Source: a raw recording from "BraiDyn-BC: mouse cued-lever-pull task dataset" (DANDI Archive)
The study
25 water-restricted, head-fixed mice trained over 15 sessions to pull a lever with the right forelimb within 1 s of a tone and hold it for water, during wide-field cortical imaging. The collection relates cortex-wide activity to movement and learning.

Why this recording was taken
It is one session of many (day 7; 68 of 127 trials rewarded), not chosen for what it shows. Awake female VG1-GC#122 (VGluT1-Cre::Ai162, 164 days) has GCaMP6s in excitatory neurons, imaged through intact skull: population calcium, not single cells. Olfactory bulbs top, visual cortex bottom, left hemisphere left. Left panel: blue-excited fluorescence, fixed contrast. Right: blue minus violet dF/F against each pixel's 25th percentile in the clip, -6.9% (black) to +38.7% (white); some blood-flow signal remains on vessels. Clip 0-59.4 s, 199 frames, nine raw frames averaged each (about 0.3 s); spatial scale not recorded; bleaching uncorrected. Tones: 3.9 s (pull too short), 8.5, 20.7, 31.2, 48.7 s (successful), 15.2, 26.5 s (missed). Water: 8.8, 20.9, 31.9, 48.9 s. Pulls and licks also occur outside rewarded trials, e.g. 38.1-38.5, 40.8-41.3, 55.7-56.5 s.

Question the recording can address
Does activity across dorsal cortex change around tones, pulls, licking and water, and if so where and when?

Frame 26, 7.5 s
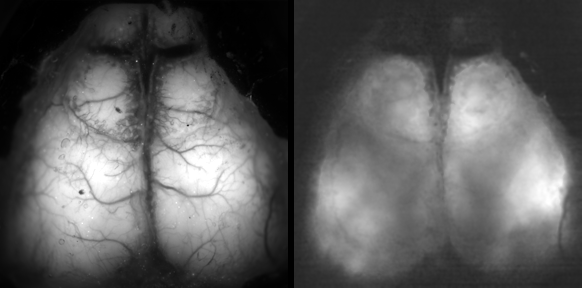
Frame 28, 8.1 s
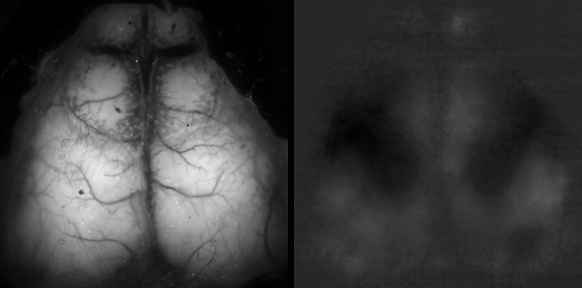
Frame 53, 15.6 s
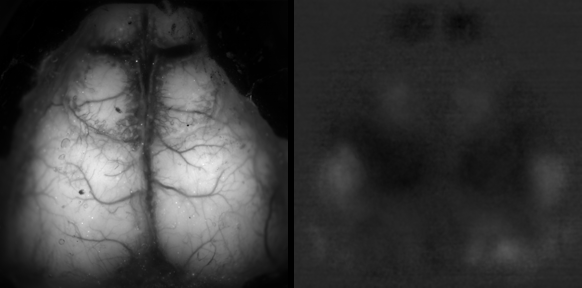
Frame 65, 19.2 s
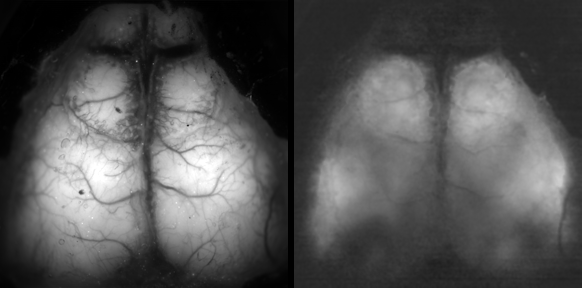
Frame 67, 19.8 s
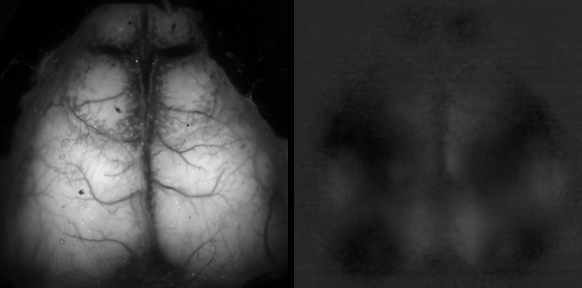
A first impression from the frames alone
Whisker-frontal and limb maps act as near mirror-image states. At 3.3, 27.0 and 55.8 s frontal and barrel cortex are active around a sharply bounded low area in limb cortex. At 9.9, 23.7, 33.9 and 50.7 s limb cortex is active while compact barrel patches drop below baseline; paired medial frontal areas are also relatively low at 9.9, 21.9, 33.9 and 46.2 s. The notes describe each state separately but not that one map is nearly the negative of the other. Established work shows that sensory and motor areas can inhibit one another and that thalamic gating is area-specific. A push-pull switch between whisker and limb processing is a guess; a change of behaviour from whisking to limb use could give the same pattern without direct competition.

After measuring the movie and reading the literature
Whisker and limb cortex are not mirror images
Whisker and limb cortex sometimes look like opposites in single frames of this mouse, but across six movies from four mice limb cortex was usually raised when whisker cortex peaked (48 of 58 peaks), and the mirror image over time appears only after the whole-cortex average is subtracted.

Tests that could not be run come first: whisker-video regression and inhibitory-cell imaging, which the proposed switch needs. The tests that could be run went mostly against a mirror.

The frames are as described. At 3.3, 27.0 and 55.8 s barrel cortex is bright (5-30%) around a limb area near zero; at 9.9, 23.7, 33.9 and 50.7 s limb cortex is bright (8-18%) while barrel cortex is 2-5% below baseline. The blue-only panel agrees, and reconstructed violet is flat in barrel cortex at the last three times, so blood flow does not explain those dips.

Over the minute this is not a mirror. Barrel cortex averaged below baseline in 2 of 11 limb episodes, and limb cortex was above its median at 8 of 10 barrel peaks. Across six movies from four mice the counts are 2 of 54 and 48 of 58. Zero-lag correlation is +0.22 here and +0.34 to +0.87 in the other five. It becomes about -0.6 only after regressing out the cortex-wide mean, and 27% of random region pairs with similar raw correlation become as negative. Regressing pulls, licks and load leaves +0.60. The first reader's own refutation condition, negative only after global-signal removal, is met at zero lag. Frame selection and mean removal could therefore have produced the mirror impression; they did not produce the raw dips.

Measurements against my reading: in one session of the same mouse the global-regressed value is beyond 98% of matched pairs; three of six movies show lagged anticorrelation stronger than every circular shift, and three do not; excluding bursts gives -0.11; behavioural events predict barrel cortex poorly. A related spatial component recurs clearly in three other movies and weakly in two, so the contrast is a reproducible secondary mode, 7% of variance here.

The best reading is sequential recruitment of body-part networks. Seen: limb cortex rises with licking and pulling; barrel and medial frontal cortex burst together. Untested: that the bursts are whisking, and any inhibitory mechanism. Burst undershoot is not a general cause (7 of 54); quieting during reward licking may explain the dips (low after 6 of 10 rewards).

Barrel-motor co-activation is a known consensus network (PMC5328594). The source text reports secondary motor cortex returning to baseline while limb somatosensory cortex stays raised after reward, half of this contrast. I found no printed barrel-limb opposition in the passages read, and the data show little that needs one.

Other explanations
1. Push-pull inhibition between whisker and limb processing. For: focal bilateral barrel dips in the main movie, the -0.73 in rec_16130761 and lagged anticorrelation in 3 of 6 movies. Against: zero-lag r positive in 6 of 6, +0.49 to +0.75 after behaviour regression, barrel mean below baseline in 2 of 54 limb episodes. Deciding test (inhibitory imaging or perturbation) cannot be run. About 0.05.
2. Barrel/frontal quieting during reward licking, as the cause of the dips only. For: barrel -3.0 to +1.5% at 1-4 s after water in 4 of 4 rewards here (median 3.1%), -0.3% in one of two in rec_16130761, -0.2% in rec_16131017. Against: 3.4-4.6%, at or above the movie median, in the other 4 rewards analysed. So low in 6 of 10. About 0.5.
3. Undershoot after large bursts. Now tested: 2-4 s after barrel peaks, barrel is below 0 in 3 of 8 here and 7 of 54 in all. May add to the 23.7 and 50.7 s dips; not a general cause. About 0.1.
4. Blood flow. Against: violet near 0 in barrel at 23.7, 33.9 and 50.7 s; cannot be excluded at 21.9 s (violet -3.5%). About 0.05.
5. Mean removal or display scaling. Explains the negative correlation, not the raw frame values.

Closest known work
Nearest opened: PMC5328594 (Xiao et al. 2017, passages). Same: barrel activity linked to bilateral barrel and motor cortex as a consensus network, with hindlimb as a reference region outside it; seed maps made after subtracting global fluctuation. Differs: no barrel-limb opposition found in the passages, no lever task. Left as new: only a description of how this network and limb cortex alternate in a few epochs of one mouse.
PMC12307678 (source, passages): same data; limb area stays up after reward while MOs returns to baseline. No barrel-limb test found.
PMC9671502 (Mitelut et al. 2022, passages): wide-field around lever pulls; limb cortex generally most informative of upcoming pulls. Not about opposition.
PMC8285666 (Esmaeili et al. 2021, passages): deactivation of tongue/jaw cortex while whisker and frontal areas are excited. Same kind, different pair and task.
PMC10592480 (passages): cortex-wide states in awake mice; no such pair found.
PMC13738511 (opened, abstract only): rotational mode predicts cue-evoked lever pulls; maps not readable, may overlap with the lagged effect.
PMC4923135 (not opened, search result): abstract says global regression may introduce spurious negative correlations in fMRI.

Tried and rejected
Blue-only panel: raw barrel-limb r 0.24-0.36, after global regression -0.45 to -0.57, so the violet subtraction is not the cause. Circular-shift null: raw r is at the edge of its 95% range, so weakly positive at most. Quiet-frame subset (-0.27) not counted as evidence because choosing low-global frames biases r negative. Burst exclusion: -0.11. Burst undershoot: 7 of 54, not general. My first report said the lagged effect was confined to one mouse and called lags uncorrected; the max-lag test in a check corrects both. ROIs in other mice were placed by eye; the barrel site in rec_16130882 is uncertain, so its counts carry less weight. Tests that could not be run: whisker-video regression, inhibitory-neuron imaging, perturbation. One further literature search was refused.

